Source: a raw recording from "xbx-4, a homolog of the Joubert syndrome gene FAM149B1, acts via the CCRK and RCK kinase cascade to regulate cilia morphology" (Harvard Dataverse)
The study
The authors study XBX-4, the C. elegans homolog of the Joubert syndrome protein FAM149B1, in sensory cilia. They filmed GFP-tagged XBX-4 in live wild-type and dyf-18 mutant worms (DYF-18 is the worm's CCRK kinase), in amphid (head), phasmid (tail) and AWA olfactory cilia, to make kymographs and measure particle velocities.

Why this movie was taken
It is one of several recordings of AWA cilia in the head of a dyf-18(ok200) mutant; wild-type AWA recordings are the comparison. All deposited recordings are included, used for kymographs or not, so movement should not be assumed. Grey is XBX-4::GFP, expressed from a gpa-4-derived AWA promoter (promoter and tag order inferred from the file name). Dendrites and autofluorescence may also appear; no structure is labelled. One channel (488 nm), single plane, 512 x 512 px, 0.133 µm per pixel; 299 frames, 0.302 s apart, 0 to 90.0 s. Each frame averages 3 raw frames taken 100.7 ms apart, which can blur fast motion. Contrast is fixed (gamma 0.57), bright spots may clip, and bleaching is uncorrected. The stack was probably motion-aligned: shifting black borders and whole-image jumps or rotations can be artefacts. No stimulus is recorded; age, immobilisation and orientation are unknown.

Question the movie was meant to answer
In a dyf-18 mutant, where is XBX-4::GFP in the AWA cilia, and does any of it move along them; if so, in which direction and how fast?

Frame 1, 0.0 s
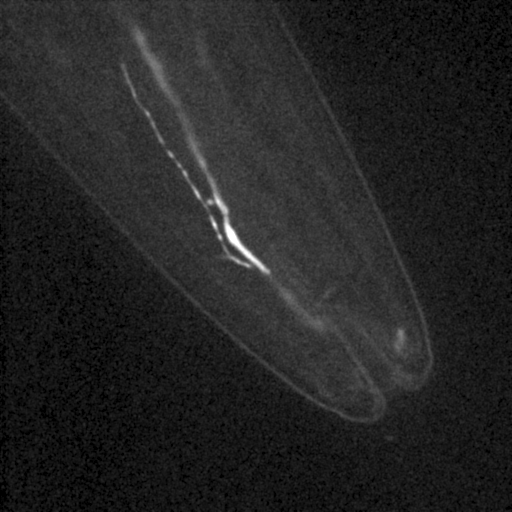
The AWA olfactory neuron sends a dendrite toward the nose, where it ends in a sensory cilium embedded near the amphid sheath glia. In wild type, that cilium divides beyond a single transition zone into many fine branches (PMC3965213), enlarging the membrane available for odour receptors. Intraflagellar transport builds and maintains cilia: kinesin-2 motors carry cargo from base to tip and dynein-2 returns it. In other work, loss of DYF-18/CCRK or its partner kinase DYF-5 elongates cilia, and the pathway sets axonemal microtubule stability and AWA branching (PMC9391949). The movie tests whether XBX-4 enters and travels along such a cilium.

Here XBX-4::GFP fills the dendrite moderately and is most concentrated where the neuron swells into a bright stretch of roughly 10 µm, probably around the ciliary base. A dimmer continuation runs on for about 10 µm more, ending some 12-14 µm behind the nose. From near the front of the swollen stretch, a thin process hooks back and runs posteriorly beside the dendrite for about 30 µm. It is probably an overlong, recurved cilium or ciliary branch, although the join is unresolved, and an ectopic branch of the ciliary base or another cell's process remains possible. XBX-4 is beaded along it, as expected if the protein sits in transport trains, but static clusters or varicosities would look the same. One frame cannot show movement, and base-to-tip direction depends on confirming which end is the base.

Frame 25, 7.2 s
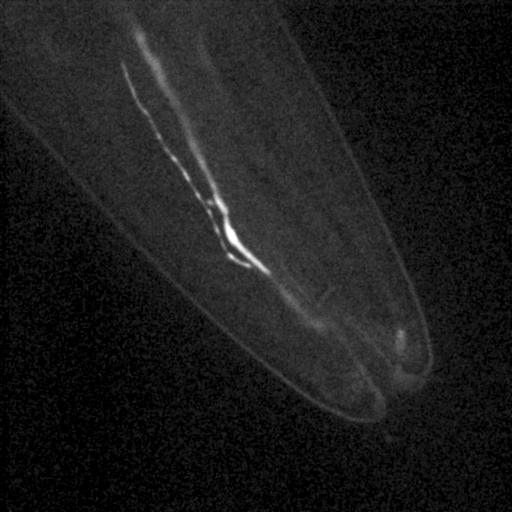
XBX-4 moves along the thin process in both directions, so the process very probably is a cilium running intraflagellar transport. Between 0.0 and 7.2 s, bright beads along the shaft travel posteriorly, away from the bend, while the process keeps its course and its posterior end stays put. One bead beyond the small fixed spot advances at about 0.9 µm/s and beads near the bend go slower, within the range of kinesin-2. Fainter streaks cross them toward the bend at roughly 2.6 µm/s. The small spot between process and dendrite holds its position, which excludes a shift of the whole head, and fixed varicosities cannot explain the beads.

Slow, bright traffic one way and fast, faint traffic the other way is the usual pattern of kinesin-driven delivery and dynein-2-driven return, which places the ciliary base at the bend. The return is faster than in other worm cilia, where 1.1-1.7 µm/s is reported (PMC3112216, PMC5331336). A compact spot at the bend is a load just setting out. The swollen stretch remains strongly loaded with XBX-4, as expected if it holds a large pool that individual trains hardly alter.

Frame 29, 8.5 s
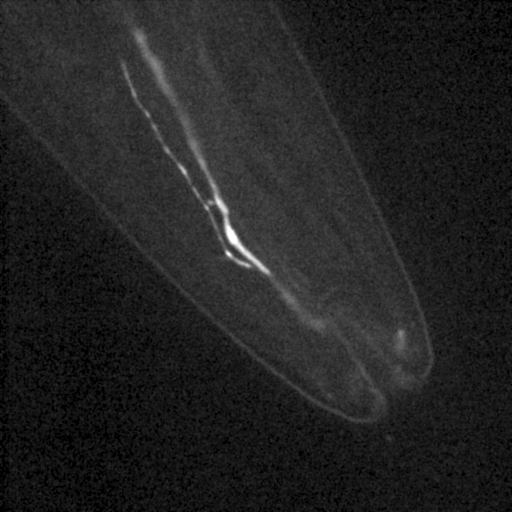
XBX-4 keeps travelling posteriorly within the thin process, and over only 1.3 s individual loads can be followed. The process keeps its shape and its posterior end does not move. Midway along the shaft, the brightest bead and the next one posterior to it both advance by about 1.2-1.3 µm. As they shift smoothly through the intervening moments, they are the same beads, moving at roughly 1 µm/s, within the range known for kinesin-2-driven transport. Nearer the bend a faint bead runs the other way, covering about 3.5 µm in the same time, too fast for a kinesin but suited to dynein-2 return.

Between the small fixed spot and the bend, the beaded signal becomes smoother while the bend brightens, probably because one load has moved on and another is gathering. The swollen stretch keeps its large XBX-4 pool, so loss of DYF-18 does not exclude XBX-4 from the process or stop its movement, if the process is indeed AWA cilium.

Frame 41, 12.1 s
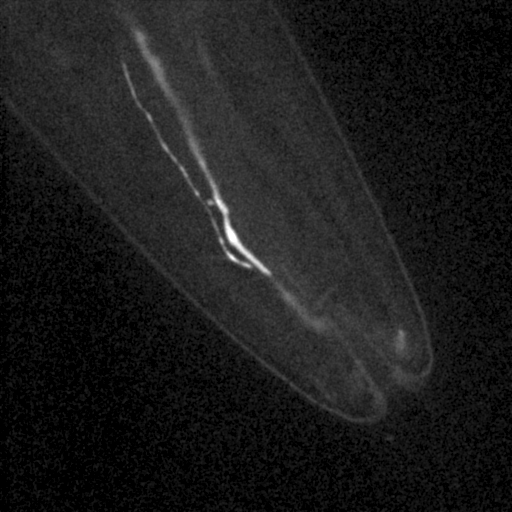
XBX-4 becomes less clumped along the middle of the thin process but occupies more of the bend, as earlier loads move away and a large new one forms behind them. The bright mid-shaft bead of 8.5 s has travelled nearly 4 µm posteriorly by 12.1 s, at about 1 µm/s, and can be followed the whole way, so this is transport and not a chance match with a neighbour. At the bend, the compact spot has become a longer, brighter stretch that begins to creep posteriorly, with an earlier small bead just ahead of it.

Farther back, weak beads slow and reverse about 26-27 µm along the process, so a spot seen at almost the same place in both frames is better explained by trains turning around there than by a fixed varicosity. Trains thus convert from delivery to return a few micrometres short of the visible posterior end, which shows no build-up. The swollen stretch dims slightly while the dendrite and the front end brighten, so the focal plane is drifting and the dimming is not evidence that the pool is being spent.

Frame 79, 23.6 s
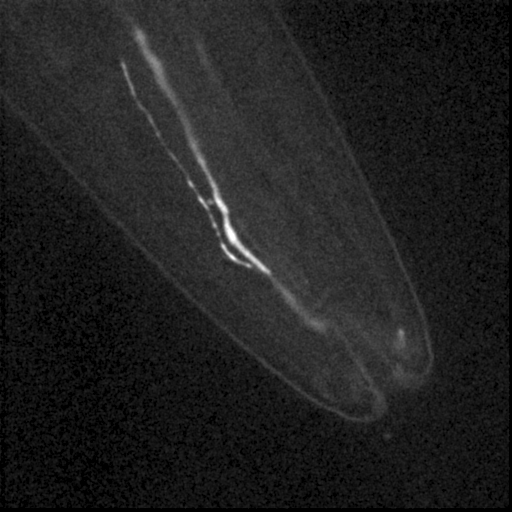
XBX-4 runs a full transport cycle in this interval, with loads carried to the far part of the thin process and then returned. The brightest train, mid-shaft at 8.5 s, slows over its last few micrometres, stops near 27.5 µm from the start of the hook at about 18.5 s, and reverses, sending fainter material back toward the bend at about 2.5-2.7 µm/s. Another train turns at the same region near 14 s. Turnaround without a pile-up suggests that switching from kinesin-2 to dynein-2 still works without DYF-18, although mammalian CCRK supports retrograde trafficking and tip turnaround (PMC8500422).

At the bend, the bright stretch of 12.1 s breaks up by about 16 s because that load has departed; by 23.6 s it lies farther along the shaft and a second, equally large load occupies the bend. The row of beads beside the small fixed spot is this traffic passing. Posterior loads move at about 0.6 µm/s near the bend and about 1 µm/s beyond, so the direction is now clear. The posterior end neither extends nor brightens, as expected if delivery is balanced by return.

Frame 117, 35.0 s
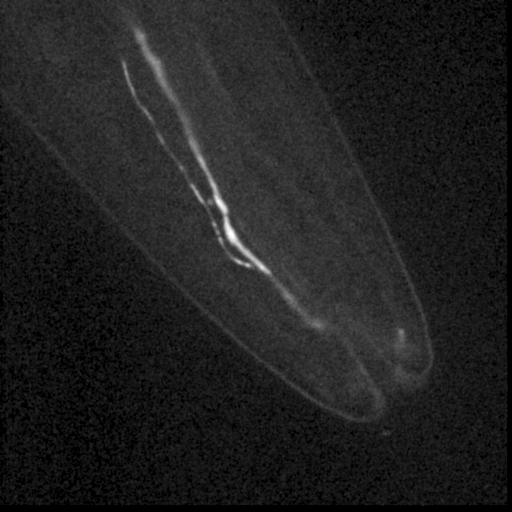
XBX-4 is still travelling through the thin process, and a large load can be followed posteriorly from the bend. At 29.3 s it is a bright segment on the shaft between the bend and the small fixed spot; it reaches the level of that spot by about 33 s and sits just beyond it at 35.0 s. It covers about 5 µm in 5.7 s, roughly 0.9 µm/s, after moving at only about 0.5-0.6 µm/s nearer the bend. An earlier load well ahead of it is faster still, about 1.1 µm/s. This stepwise acceleration resembles other worm cilia, where slow kinesin-II gives way to faster OSM-3 (PMC5331336).

Smaller trains turn around about 27 µm along the process near 26.5 and 32.5 s, and one of them starts back toward the bend from about 33.5 s. The bend carries less XBX-4 than at 23.6 s because its large load has moved on faster than it was replaced. The posterior end shows no build-up. The swollen stretch is now about a quarter dimmer than at the start, while the dendrite and front end are brighter, which points to slow drift in depth. The acceleration and the turnarounds place the bend at the base side.

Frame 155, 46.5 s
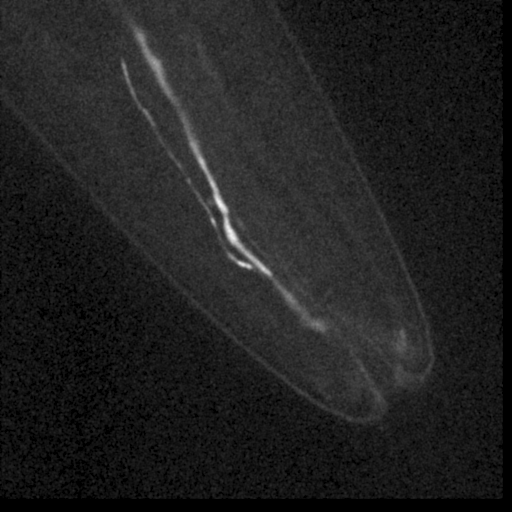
XBX-4 is carried posteriorly in discrete loads along the thin process while other XBX-4 returns along the same track. The bright segment just behind the small fixed spot at 35.0 s lies about 5 µm farther back at 40.8 s, roughly 0.9 µm/s, and then speeds up to about 1.1 µm/s. At the same time, at least three narrow return trains run the other way at 2.5-2.8 µm/s: one sets off from the far turnaround near 34 s and reaches the bend by about 43 s, and two more cross the shaft from about 41 s to reach it by 46-47 s. Such different speeds in opposite directions suit kinesin-2 delivery and dynein-2 return.

The bright segment behind the fixed spot at 42.6 s is where slower posterior loads and these return trains cross. A bead between the bend and the fixed spot advances by only about 1 µm from 44.7 to 46.5 s, still at the slow pace seen near the base. The bend is weak near 44 s and bright again at 46.5 s, as a new load forms and returning trains arrive. The fixed spot, the shaft and the swollen stretch fade gradually while the dendrite and front end brighten, as expected from drift in depth. The posterior end does not visibly change.

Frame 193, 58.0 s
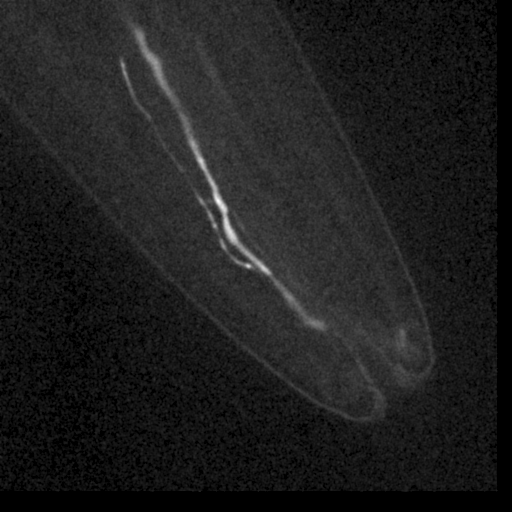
XBX-4 continues to leave the bend and move along the shaft in discrete loads, and a burst of return trains follows a large delivery. The broad load tracked since the bend slows near 28 µm along the process at about 48-50 s. From about 51-53 s several narrow trains set off from the last few micrometres before that region and run back toward the bend in parallel at about 2.5 µm/s, crossing the middle of the shaft by 56-58 s. The large load therefore appears to split into smaller return trains, as expected if trains are remodelled before dynein-2 carries them back.

The bend carries a bright stretch until about 50 s and is thinner by 58.0 s, when several segments line the shaft between it and the small fixed spot. The bead just anterior to that spot at 46.5 s moves 2.5-3 µm posteriorly by 50.4 s, roughly 0.6-0.7 µm/s, the slow pace seen near the base. A compact spot remains at the anterior end of the hook and brightens near 44-45 s, just before the new load moves off, so it is probably a docking or assembly site at the ciliary base. The posterior end neither extends nor accumulates XBX-4. The middle shaft and the swollen stretch keep fading as the dendrite brightens, mostly from drift in depth.

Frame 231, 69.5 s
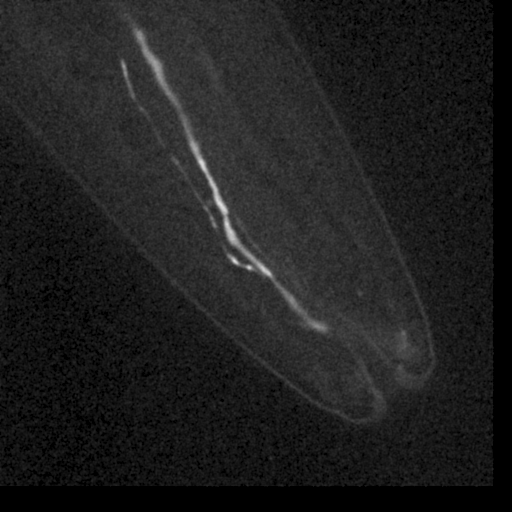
XBX-4 gathers at the start of the hook and leaves it in pulses, as if trains form there before moving along the probable cilium. The return trains seen crossing the shaft at 56-58 s reach the bend between about 59 and 62 s, so the bright, compact stretch at 61.9 s probably combines arriving material with a new load setting out. It separates by 63.7 s as posterior loads leave at about 0.7 µm/s. A second stretch follows a sharp rise of the spot at the hook's anterior end at 66-67 s, with no return trains visible, and its main load lies about 2 µm along by 69.5 s, also at about 0.7 µm/s.

Both pulses start in that compact spot and only then spread into the bend, while neighbouring structures do not brighten. This favours assembly or docking at the ciliary base over a turn through the focal plane. An older load crosses the middle of the shaft at about 1.2 µm/s, so trains still speed up away from the base. The posterior end holds its position and shows no build-up of XBX-4. The swollen stretch continues to dim with the slow drift in depth.

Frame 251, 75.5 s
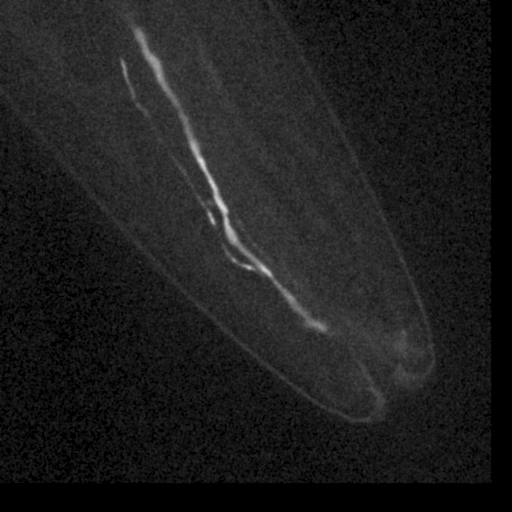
XBX-4 travels posteriorly along the thin process, and here one load can be followed with confidence. The compact spot on the bend at 69.5 s moves up the curve by 71.6 s, clears it by 72.5-73.4 s, and reaches the shaft just anterior to the small fixed spot by 75.5 s as an elongated segment. It covers roughly 6 µm in 6 s, about 1 µm/s, faster than its first 2 µm, so it gains speed after leaving the start of the hook.

A second spot appears on the bend by 73.4 s, then gives way to a smoother signal at 75.5 s, in keeping with pulsed release. In other worm cilia kinesin-II alone moves at about 0.5 µm/s, both kinesins together at 0.7-0.8 and OSM-3 alone at about 1.2 (PMC3112216), so the load may be passing from a kinesin-II-rich to an OSM-3-driven state, which fits the bend as the base side. The posterior end does not extend or accumulate XBX-4. Return trains are hard to see here because the shaft has become dim, so their absence means little.

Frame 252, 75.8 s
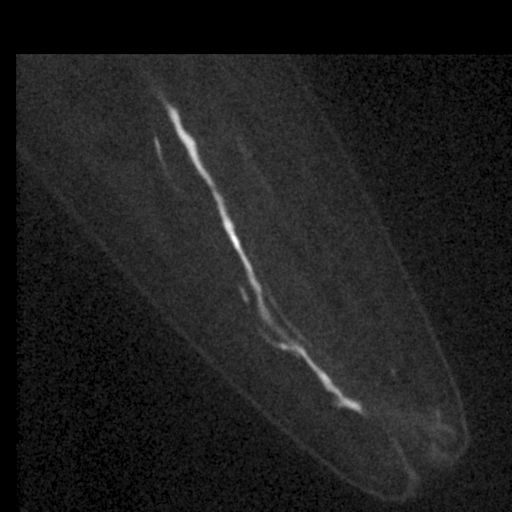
The head has probably tilted or moved slightly in depth, so the 0.3 s change mainly shows different parts of the AWA processes and not sudden transport. XBX-4 fades along much of the thin shaft and bend while the anterior end of the main process sharpens; at about 1 µm/s, trains would cover only 0.3 µm. The large shift of the head moves with the image borders, so it is mostly an alignment artefact.

This plane adds anatomy. The start of the hook meets the main process smoothly, about 11 µm behind its anterior end, favouring a shared origin. A fainter process is clearer on the opposite side of the main process; it may be another AWA branch, although another cell's process is possible. The anterior end lies about 12-14 µm behind the nose.

The load near the fixed spot remains visible, and any advance is too small to measure reliably. The dim shaft is no evidence that XBX-4 was lost or delivery stopped.

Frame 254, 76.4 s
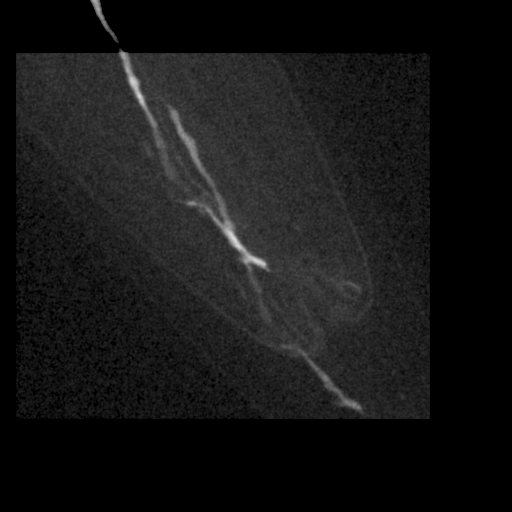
AWA has not sprouted new processes. The second set of processes at 76.4 s is the same neuron shown twice, because the alignment jumped among the three raw images averaged into that frame. The swollen segment, the dendrite and the nose each reappear about 23 µm away by the same offset. The image borders moved by a matching amount, so the head itself probably barely moved. The brighter copy likely comes from two of the raw images.

At about 1 µm/s, an XBX-4 train would advance only about 0.6 µm over this interval, and with the two copies overlapping, no load can be tracked. The faint process beside the swollen segment is clearer at 76.1 s and seems to recur in both copies, so it is a real structure, perhaps a second AWA branch. The hook stays dim, most simply because the head is still tilted out of the earlier plane. The dimming of the swollen segment in the fainter copy reflects averaging, not loss of the XBX-4 pool.

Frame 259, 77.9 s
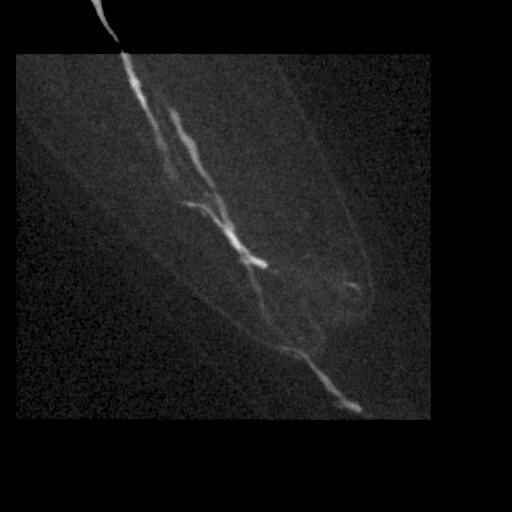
The AWA neuron and head hold still over this interval, and XBX-4 shows no resolvable redistribution. Between 76.7 and 77.6 s only one dendrite and one main anterior process are present, matching the brighter copy at 76.4 s. The second set at 77.9 s is the alignment jump again, so brightness where the copies cross cannot be read as XBX-4 build-up.

The single views show XBX-4 persistently concentrated at the anterior end of the main process, with a short side spur and a faint extension toward the nose. These could be small ciliary branches or the start of a process leaving focus. The path seems to step sideways where the bright arm is the first part of the hook, at the same 11 µm from the anterior end as before. In this plane the main process runs smoothly into that arm, which supports the hook as part of AWA, while the dendrite joins from the side as a dim, defocused stretch. The rest of the hook stays too dim to track loads because the head remains tilted, so this interval says nothing about whether transport continues.

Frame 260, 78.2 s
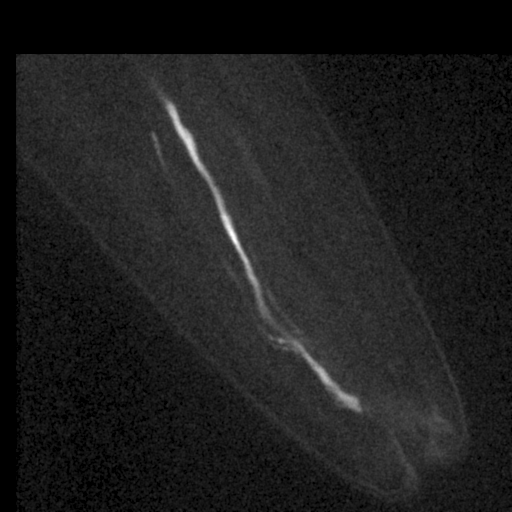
The AWA neuron has not changed its structure. The head is seen once again, so the second dendrite at 77.9 s was the alignment jump, and the brighter dendrite and anterior process at 78.2 s mostly reflect the end of split averaging and a slightly different focal plane, not new XBX-4 delivery. At about 1 µm/s, a train would advance only 0.3 µm.

The plane clarifies the anatomy. XBX-4 signal now runs unbroken from dendrite into the main anterior process, so the weak gap noted at 77.9 s was probably a dip out of focus. The small beaded spurs where the path steps sideways are the first part of the hook, with its bend dim beside them, and the thin process on the opposite side remains faint. The short, isolated stretch beside the dendrite farther back has the position and slant of the hook's posterior end relative to the rest of AWA, so both ends of the hooked process are in view while its middle lies out of the plane. No load can be tracked.

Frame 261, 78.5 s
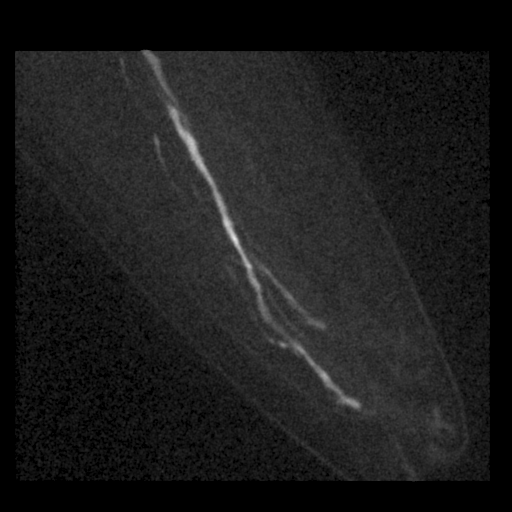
The AWA neuron has not forked: the branch that seems to leave the dendrite at 78.5 s is its own anterior process shown a second time by another alignment jump. The anterior end, the dendrite and the short stretch beside it all reappear about 11 µm away by the same offset, and the dendrite's apparent extra length is the same duplication. A real ciliary branch of this length could not assemble in 0.3 s, because axonemes lengthen by adding tubulin at their tips, over minutes to hours.

The brighter copy keeps the position and course of 78.2 s, so AWA itself barely moved, and its dimmer XBX-4 signal mostly reflects split averaging, not loss of protein. The anterior end and the first part of the hook look crisper, probably from slight refocusing. The posterior end of the hook, beside the dendrite, can be followed a little farther forward, supporting one continuous process whose middle lies out of the plane. No XBX-4 load can be tracked.

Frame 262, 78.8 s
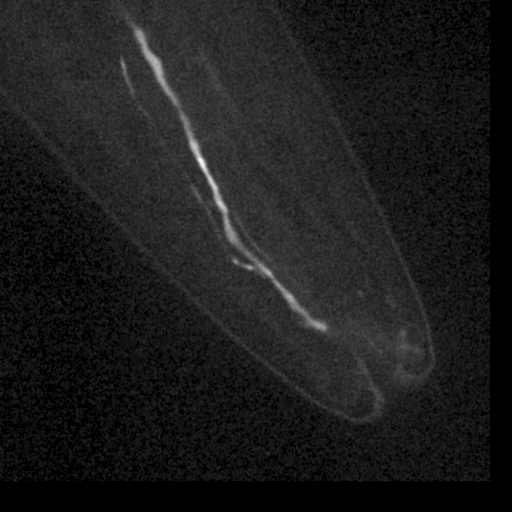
The AWA neuron shows no real change, and XBX-4 transport remains untestable over 0.3 s. The neuron is seen once again, now where the fainter copy lay at 78.5 s, so the missing fork and the apparent 11 µm shift are alignment effects, not retraction. The crisper, brighter XBX-4 signal reflects the end of split averaging, with perhaps a small refocus.

This view helps join the anatomy. The curved process about 3 µm long that meets the main AWA process roughly 11 µm behind its anterior end is the start of the hook, unchanged from before the tilt. Thin XBX-4-bearing stretches behind it line up interruptedly with its posterior end beside the dendrite, covering about 30 µm, so the recurved process is returning to the plane in pieces. The lips are sharp too, and the main process ends about 12-14 µm behind them. Its anterior end and the dendrite are brighter than before the tilt while the swollen stretch between them is dim, as expected if different depths are in focus.

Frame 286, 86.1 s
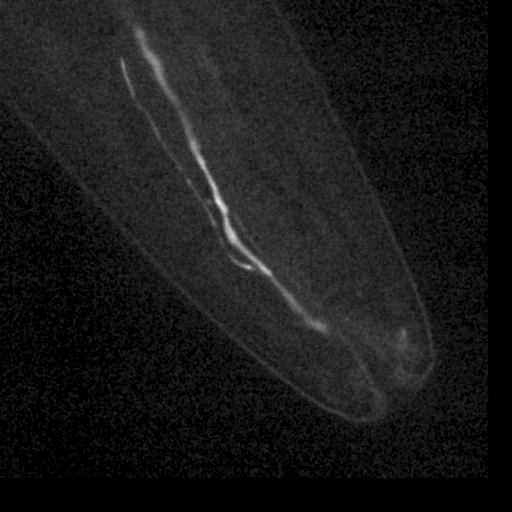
AWA's hooked process comes back into the focal plane, and XBX-4 loads again move posteriorly along it at about 1.1 µm/s. The separated pieces seen at 78.8 s join into a nearly continuous, roughly 30 µm process beside the same small fixed spot, favouring a single recurved cilium or branch over a neighbouring process. Its return is refocusing, not growth, because the posterior end stays put, the swollen stretch brightens, and the anterior end and dendrite dim together.

Several loads can be followed as parallel tracks. Between 82.4 and 84.9 s, one near the fixed spot and another farther back each shift posteriorly by about 2.5-3 µm, and another leaves the bend from about 79 s and passes the fixed spot by 86.1 s. Their parallel advance suits kinesin-2 trains moving away from the junction, the likely base side, so transport survives both the tilt and the lack of DYF-18. A few faint streaks run back toward the bend at something over 2 µm/s, but the signal is too weak now to measure return traffic well. No build-up appears at the posterior end.

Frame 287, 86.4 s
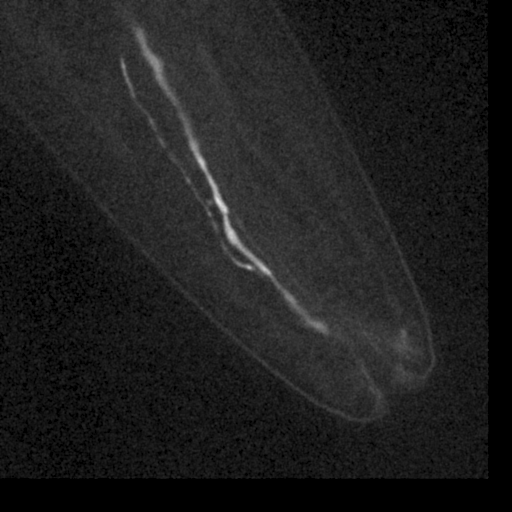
XBX-4 transport cannot be measured over this 0.3 s, because a train at about 1 µm/s would advance only some 0.3 µm. The AWA process keeps its shape: the hook, its junction with the main process and its posterior end all stay in place, and the swollen stretch has the same XBX-4 signal as before.

Just anterior to the fixed spot, the bright stretch of the hook splits into smaller beads, with the foremost slightly farther posterior, while the bend changes little overall. This is compatible with the load there continuing posteriorly, as it does before and after, but a single step is within the noise. The head's outline does not shift measurably, so rolling or movement in depth is not needed. The overall rise in haze includes the area outside the worm and mostly reflects an unusually dark preceding frame, so it is not new XBX-4. The evidence for transport still rests on the longer runs.

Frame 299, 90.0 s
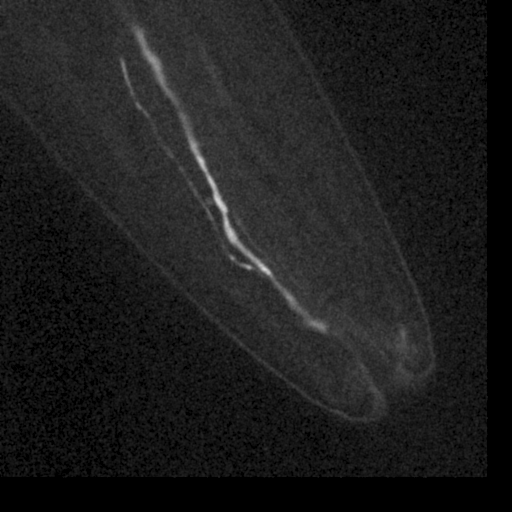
AWA's hooked process releases another pulse of XBX-4 from its junction with the main process, repeating the pattern seen at 69.5 s. From about 87.6 to 88.8 s the signal gathers near the start of the bend; by 90.0 s a separate spot lies about 2 µm farther round the curve, having moved at roughly 1 µm/s. The change stays local while the junction, main process and posterior end hold their positions, so train loading and departure explain it better than head movement.

The bead that stands out toward the posterior end at 90.0 s is a load that has come down the shaft over the preceding seconds and slowed at about 28 µm along the process, the same turnaround region as in the first half of the movie; the end itself neither extends nor accumulates XBX-4. Over the whole movie, XBX-4 moves away from the junction at about 0.6 µm/s at first and about 1.1-1.3 µm/s farther out, and returns at about 2.6 µm/s, without DYF-18. Whether any of this differs from wild type cannot be judged here.

